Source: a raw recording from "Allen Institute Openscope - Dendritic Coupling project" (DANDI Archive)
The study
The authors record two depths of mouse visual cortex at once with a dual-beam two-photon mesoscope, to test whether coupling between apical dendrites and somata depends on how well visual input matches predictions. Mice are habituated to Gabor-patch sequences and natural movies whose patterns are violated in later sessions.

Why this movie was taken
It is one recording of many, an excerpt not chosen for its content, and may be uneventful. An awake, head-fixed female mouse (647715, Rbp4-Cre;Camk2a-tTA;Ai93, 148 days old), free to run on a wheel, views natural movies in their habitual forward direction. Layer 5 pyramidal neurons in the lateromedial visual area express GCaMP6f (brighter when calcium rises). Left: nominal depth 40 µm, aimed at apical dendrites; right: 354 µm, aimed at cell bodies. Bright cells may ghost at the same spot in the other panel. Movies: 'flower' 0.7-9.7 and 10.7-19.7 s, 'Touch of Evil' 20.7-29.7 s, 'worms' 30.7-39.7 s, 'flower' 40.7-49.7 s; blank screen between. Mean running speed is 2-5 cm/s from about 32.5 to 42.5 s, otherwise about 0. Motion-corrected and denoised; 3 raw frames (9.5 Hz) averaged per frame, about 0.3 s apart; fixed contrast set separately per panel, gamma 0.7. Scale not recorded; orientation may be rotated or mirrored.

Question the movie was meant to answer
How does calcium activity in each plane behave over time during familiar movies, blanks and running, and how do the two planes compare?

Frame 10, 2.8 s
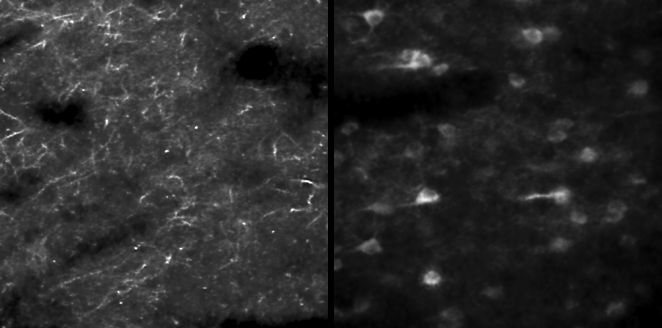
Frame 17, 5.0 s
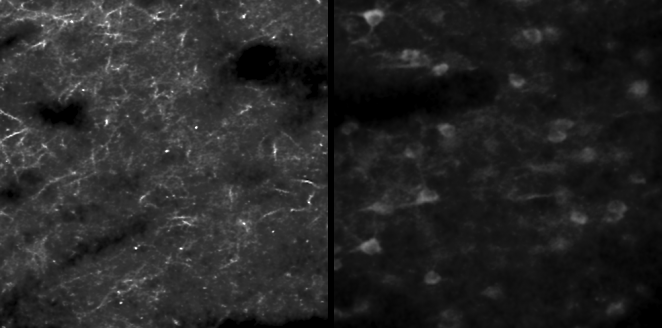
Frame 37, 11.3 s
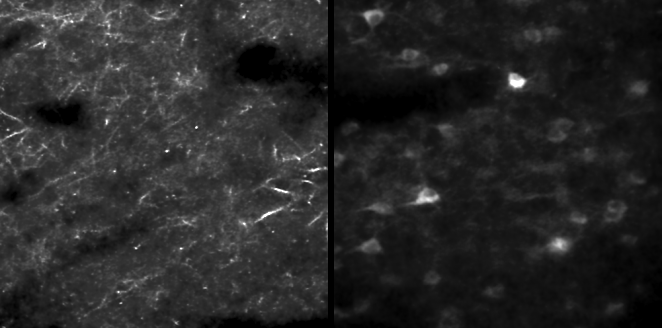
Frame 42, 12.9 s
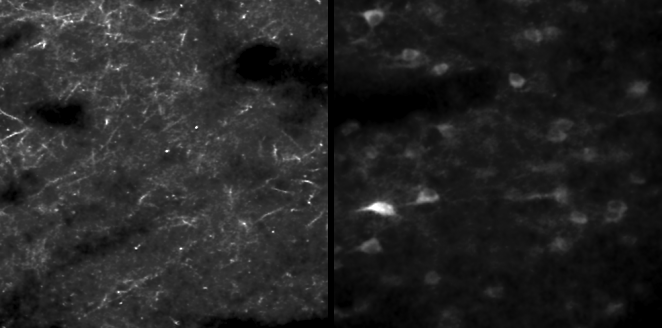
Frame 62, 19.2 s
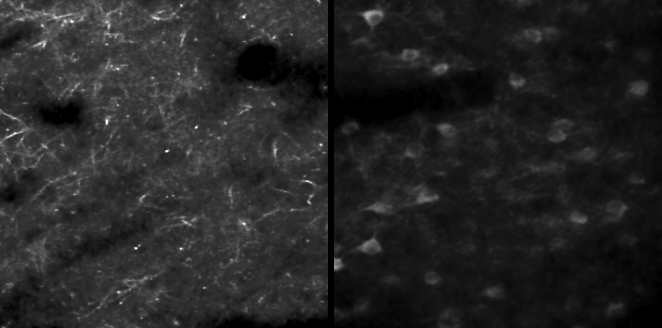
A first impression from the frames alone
A tuft branch fires about 1 s into all three 'flower' showings, at rest and while running. Seen: the limb flares at 1.6, 11.7 and 41.6 s, 0.9-1.0 s after each onset, and at no comparable strength elsewhere. The third response comes after two other movies and during running, and lasts longer. Inference: content-locked tuft activity whose timing survives a state change, whether inherited from somatic spikes or driven by feedback. Three trials cannot establish reliability.

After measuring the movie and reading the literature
Cortical dendrites respond early in one familiar movie
In one mouse, one of 27 groups of fine nerve-cell branches lit up about a second into all three showings of one familiar film, and not clearly at any other time in a 50-second clip.

Not testable here, and needed: reliability over the session's other flower showings, eye and pupil traces, the parent soma, and violated versions of the film. Within those limits, the first reader's observation holds for one of 27 active tuft clusters, in three of three 'flower' showings, in one clip of one mouse.

One set of thin processes near the surface brightens early in each flower showing. With a mask drawn on the first flare alone, the limb rises by 46, 40 and 43% against 1.5% noise, crossing 20% at 0.59, 0.67 and 0.71 s after onset, while the other two films give 0.2-0.3% over the same window. Elsewhere in flower it stays below about 3%, and below 2% for most of the run. Many limb pixels are clipped by the display; never-clipped pixels show the same pattern. Motion and crosstalk are poor explanations. Denoising and averaging could blur timing but not select the film.

Three adjoining segments follow the same trace (r 0.92-0.98), but the upright limb of the 'hook' does not (0.38); it also fires in 'Touch of Evil'. That the segments are one cell's tuft is inferred.

Chance is unlikely but not negligible. Correcting over 27 clusters, p is 0.007, and no other triple of showings falls below 0.08. A block-level version is weaker: shifted data sometimes beat the observed count. The excerpt holds only three flower showings.

Two parts of the reading fail or weaken. The third response is no longer than the second, at rest (1.26 s each). It also comes as running ends, so 'survives a state change' is thin.

Below, 2 of 31 soma clusters likewise respond early in all three flowers only (p 0.021). Soma cells do respond to the start of 'Touch of Evil' (7 of 31 clusters), so the limb's silence there reflects its own selectivity, tested once. The simplest account is ordinary movie tuning shared by tuft and cell bodies. The mechanism is unseen: the strongest co-tuned soma matches the limb in trial 2 (r 0.96) but not trial 1 (-0.01).

Repetition is lacking. The branch was nearly quiet under Gabors five days later; the earlier flower showing could not be registered in the tuft plane, the mapped large soma was silent at flower onset there, and a nearby flare is about 9 px off target. Two other mice show no clear same-film advantage.

The nearest opened paper, PMC6974354, reports tuft-wide, soma-coupled layer 5 signals in V1; PMC8397750 and PMC10619982 report sparse, time-precise or widespread movie tuning. What is left as new is one LM tuft cluster and three showings.

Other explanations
1. Generic response to any movie onset: limb at most about 1% in the first 3 s of 'Touch of Evil' and 'worms', though the soma plane did respond early in 'Touch of Evil' (7 of 31 clusters; flower 6, 4, 6; 'worms' 0). One showing each. About 0.08.
2. Chance timing, noticed by a reader scanning many branches: p 0.007 over 27 clusters; the block-level test is less decisive. About 0.07.
3. Running or arousal: running 0 in trials 1-2; limb at most 1.9% between 32.5 and 40.5 s of running. About 0.03. Film-locked eye movement or pupil change is untested and could mediate the locking.
4. Motion, focus or crosstalk: no shift, neighbours unchanged, no counterpart in the soma plane. Somata may ghost weakly at their own positions (2.5-9.2% in the tuft plane, not separated from local tuft activity), but none lies at the limb. About 0.01.
5. Feedback-driven tuft event independent of the soma: not excluded; parent soma unknown and 0.3 s frames cannot order compartments. About 0.1-0.15. The trial 1 mismatch favours it only if (97,198) is the parent, which is not shown.
Processing: denoising and 3-frame averaging can smear timing by about a frame and round amplitude or duration, but do not know movie identity, so could not place three flares in flower alone. Excerpting matters more: five movies of a long session were seen, and the clip could by luck hold three good trials.

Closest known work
Nearest: PMC6974354 (opened, passages). V1 L5 tuft signals are widespread, highly correlated across the tuft and coupled to the soma; visual stimulation and locomotion raise activity without changing coupling; about 3% branch-specific. Same: several tuft segments act together. Differs: V1, gratings and darkness, semi-simultaneous imaging; no repeated natural movies in the passages read.
PMC8397750 (opened, passages): V1 L2/3 neurons respond to repeated movies with sparse episodes, stable in time, variable in gain. Differs: L2/3 somata.
PMC10619982 (opened, passages): most visual neurons are movie-tuned (V1 97.3%, AM-PM 97.1%), not explained by running. Differs: spikes, LM not listed in the passages read.
PMC10860604 (opened, passages): distal dendrites and somata, Gabors and visual flow, not paired.
PMC8397766 (abstract only): V1 movie responses drift over sessions. PMC11677229 (abstract only): selective L5 tuft-wide spikes in barrel cortex.
Left as new: one LM tuft cluster with a film-specific response over three showings.

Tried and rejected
- Hook as one branch: upright limb is separate (r 0.38).
- Running lengthens the response: trial 2, at rest, equally long.
- Soma (97,198) as parent: not consistent over trials.
- Branch at P140: registration too weak; no flare evident, uninformative.
- Soma (36,151) repeating at P140: flare about 9 px from mapped position, and the patch match sat at the edge of the search; withdrawn as support.
- Wider tuft claim: only 1 of 27 clusters responds early in all three flowers (early responders per movie 2, 6, 0, 0, 9).
- Same-film reproducibility in two other mice: unclear.

